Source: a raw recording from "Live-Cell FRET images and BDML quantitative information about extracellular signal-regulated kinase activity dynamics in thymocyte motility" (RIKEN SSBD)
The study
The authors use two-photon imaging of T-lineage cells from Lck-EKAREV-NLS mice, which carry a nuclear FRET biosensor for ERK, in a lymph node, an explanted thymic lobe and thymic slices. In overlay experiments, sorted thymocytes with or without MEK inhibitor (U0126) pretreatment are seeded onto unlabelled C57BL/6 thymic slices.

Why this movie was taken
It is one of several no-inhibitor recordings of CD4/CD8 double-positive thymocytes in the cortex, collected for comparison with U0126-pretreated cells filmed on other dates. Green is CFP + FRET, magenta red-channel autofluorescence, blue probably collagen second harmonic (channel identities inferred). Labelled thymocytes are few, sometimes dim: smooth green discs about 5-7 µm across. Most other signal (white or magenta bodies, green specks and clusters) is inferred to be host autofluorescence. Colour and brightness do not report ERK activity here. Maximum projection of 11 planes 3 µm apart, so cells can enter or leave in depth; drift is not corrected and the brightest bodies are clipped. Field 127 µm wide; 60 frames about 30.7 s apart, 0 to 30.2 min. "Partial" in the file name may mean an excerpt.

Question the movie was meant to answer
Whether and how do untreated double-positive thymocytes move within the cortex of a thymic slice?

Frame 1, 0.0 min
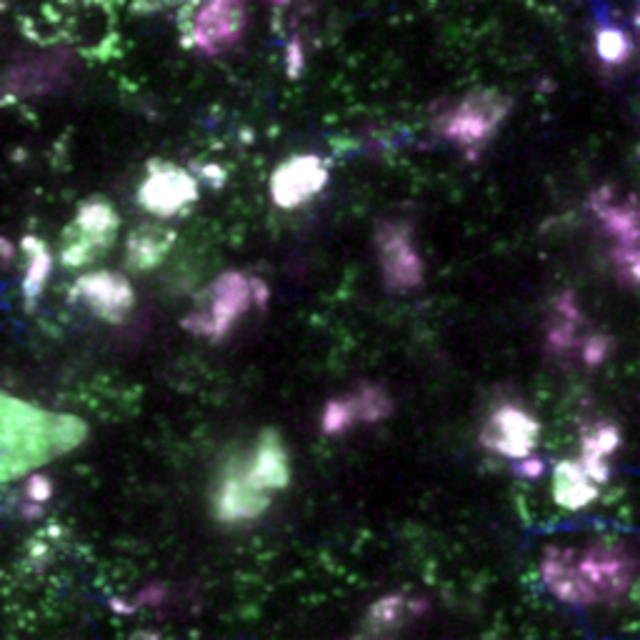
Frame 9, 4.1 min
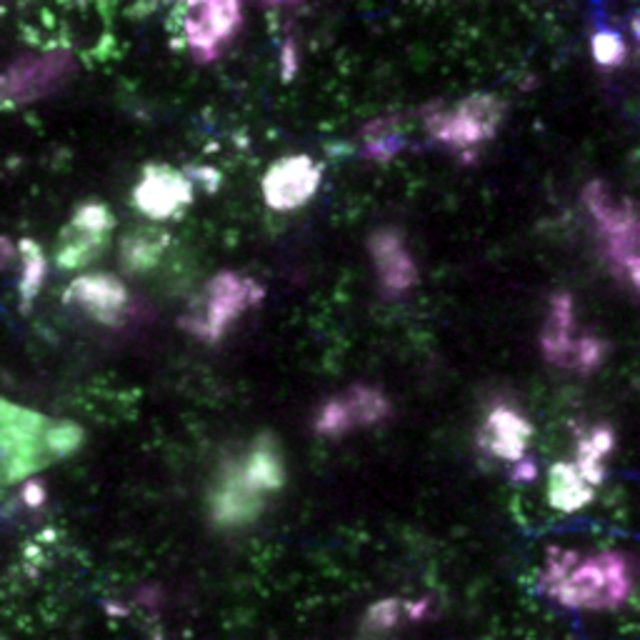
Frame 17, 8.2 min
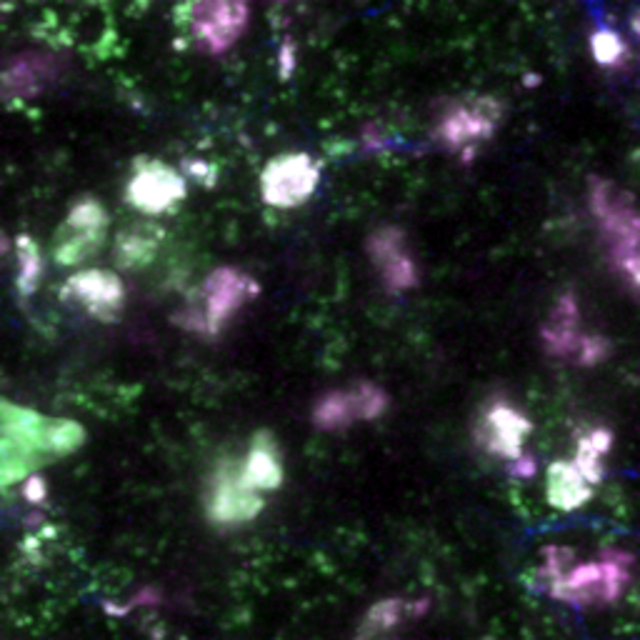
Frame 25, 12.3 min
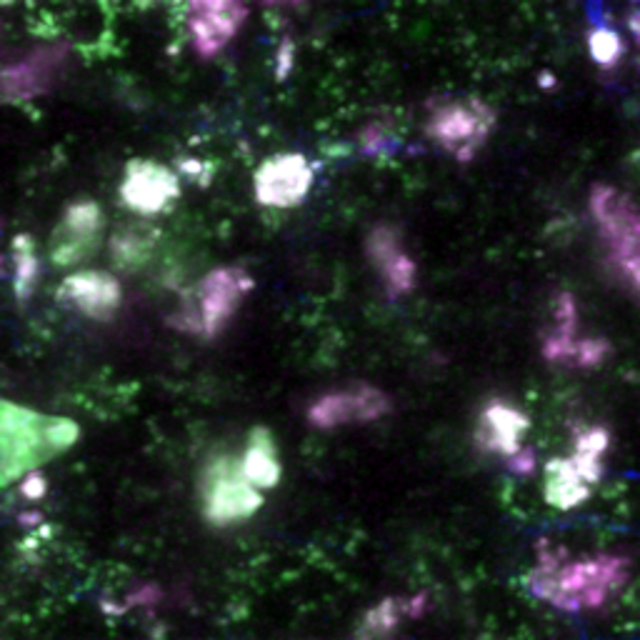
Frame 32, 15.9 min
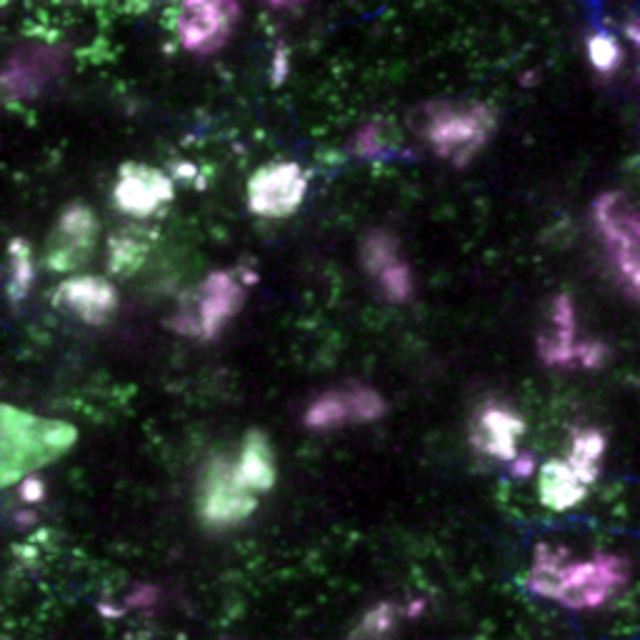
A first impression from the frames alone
Slow, roughly 10-minute brightening cycle in host bodies, partly in step with the thymocyte's shuttling. The two-lobed body is bright with an open cleft near 8-12, 19-24 and 30 min and dimmer near 4-7, 13-17 and 26-28 min. The red patch by the strand does roughly the opposite. This suggests bodies near opposite faces of the imaged depth in a slice that rises and sinks. In the notes' track, the thymocyte nears the strand at about 6.7 and 16-17 min, retreats at about 8-10 and 18-19 min, and creeps strandward while fading near 27-28 min. The timing match may be chance. It may also mean that depth shifts contribute to the apparent back-and-forth, by tilting the visible volume or swapping which nucleus is seen. The nucleus is reported through intermediate positions, which favours real crawling. A rhythm in the slice could come from the stage or perfusion temperature, or from tissue relaxation.

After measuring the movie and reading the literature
Thymus slice sways and brightens during filming
In one thymus-slice movie, 11 of 18 bright bodies in the tissue brighten or dim (8 one way, 3 the other) in step with a sideways sway of about a micrometre over ten to eleven minutes, which suggests, without proving it, that the slice moves through focus, while the one labelled thymocyte followed moves too far for the sway to explain its walk.

The two tests that would settle this cannot be run here: axial registration of the raw planes and comparison with temperature or stage logs. Depth motion is therefore inferred.

What is seen is solid in this one movie. The two-lobed body brightens at 11.3 and 21.0 min and dims at 6.7, 16.9 and 28.1 min, as the first reader said. Eleven of 18 bodies follow the same component, 8 one way and 3 the other; 7 do not. The field sways by about 1 um. Because brightening bodies might fool image registration, I measured the sway again from fine specks with bodies masked. It agreed (r = 0.98) and remained locked to body brightness (r = -0.91, phase-random p = 0.0007).

The simplest reading is that the slice moves or deforms reversibly relative to the focus, so bodies near opposite faces of the projected depth change oppositely. Maximum projection would turn a small axial shift into exactly this appearance, so I class it as an artefact. Several measurements limit that reading. The sway is uneven across tiles. Collagen signal at the strand does not follow. Speck texture returns with the component, but also in 0526_2, where bodies share one sign and ignore the sway, and raw lag similarity shows no bump. The body's sine fit only equals the 95th percentile of smooth drift, so a true rhythm is unproven. No other movie of five repeats the tight lock; one does so loosely. All five show some shared brightness and some slow sway. Heating or perfusion is a guess.

One thymocyte was followed over two excursions. It covers 8.0 by 9.6 um after drift removal, through intermediate positions, and its brightness does not follow the depth component. Its two loops turn in opposite senses (+6.8 and -15.2 um2), unlike a position fixed by depth. It is crawling. Its timing resembles the body cycle, but only one of four comparisons falls below 0.05, so entrainment is unsupported; speed does not follow the sway.

The passages read of the source paper (PMC6277225) describe random turning and no slice motion; its methods supplement and figures were unavailable. The nearest opened paper, PMC7318612, already shows opposite brightness changes from axial motion in brain. What remains is a caution for this recording: brightness, appearance and fading of projected objects should not be read as biology before depth registration.

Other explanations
1. Common laser power, gain or bleaching change, about 5%: expected to move all bodies one way; 8 and 3 of 18 move oppositely and the field sways.
2. Intrinsic host-cell or autofluorescence cycle, about 5%: does not predict locking to speck-measured sway.
3. Tissue deformation or scattering change with lateral motion but little axial shift, about 10%: the tile amplitudes are uneven; raw stacks needed.
4. Smooth aperiodic drift that resembles a cycle: about 35% as a statement about rhythm, compatible with specimen motion.
5. Depth shift produces the thymocyte shuttle, about 5%: sway too small, brightness unrelated to depth component (r = 0.02), opposite loop senses. A swap of nuclei is disfavoured by intermediate positions, but frames 9 and 17 are weak (z 2.4, 3.3).
6. Timing match with the cell by chance, about 85%: one cell, two excursions, one of four tests below 0.05.

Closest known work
Nearest, opened in passages: PMC7318612: in two-photon imaging of mouse brain, one structure brightens and another dims when the focal plane moves. Same: opposite-signed brightness from axial motion. Different: measured fast single-plane motion during running; here inferred, slow, in projected slice movies. Left as new: only that this recording probably has such an artefact.
PMC6277225, opened in passages: the source; random turning, no slice motion found.
PMC3660248, opened in passages: cortical thymocytes in slices perfused at 37 C; no such cycle in passages read.
PMC10022679, abstract only: axial and lateral drift correction.
No thymic-slice ten-minute cycle was found, but the heater and drift searches returned mostly irrelevant papers.

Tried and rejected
First thymocyte track jumped to a window border after frame 38; discarded and redone. Whole-image components of other movies were dominated by drift. Whole-frame sway could have been biased by brightening bodies, so it was re-measured from specks; it held.
Other movies, per body: 0526CD8 peaks 6.4, 19.1, 31.9 min, 3 and 3 of 9 bodies, texture return, speck sway fit 13.75 min; 0526_2 0 and 14 of 16 bodies, r 0.06 with sway, texture return; 0522 3 and 3 of 15, r -0.03 with vertical sway, no texture return (p 0.74); MEKi_DP2 2 and 5 of 15, r 0.30, none (p 0.88), though its speck sway fits 11.75 min (r2 0.86); MEKi_DP3 5 and 1 of 8, r -0.75, none (p 0.50). So mixed signs and sway fits of r2 0.62-0.93 occur elsewhere too; the short movies hold two cycles or fewer. Projection: maximum projection is itself needed for the effect, as bodies near the volume faces would gain or lose brightness; registration and display gamma and clipping affect size of change but not the opposite signs. Averaging is not involved. The file may be an excerpt, which limits cycle count. MEK1/2 drug effect not tested.

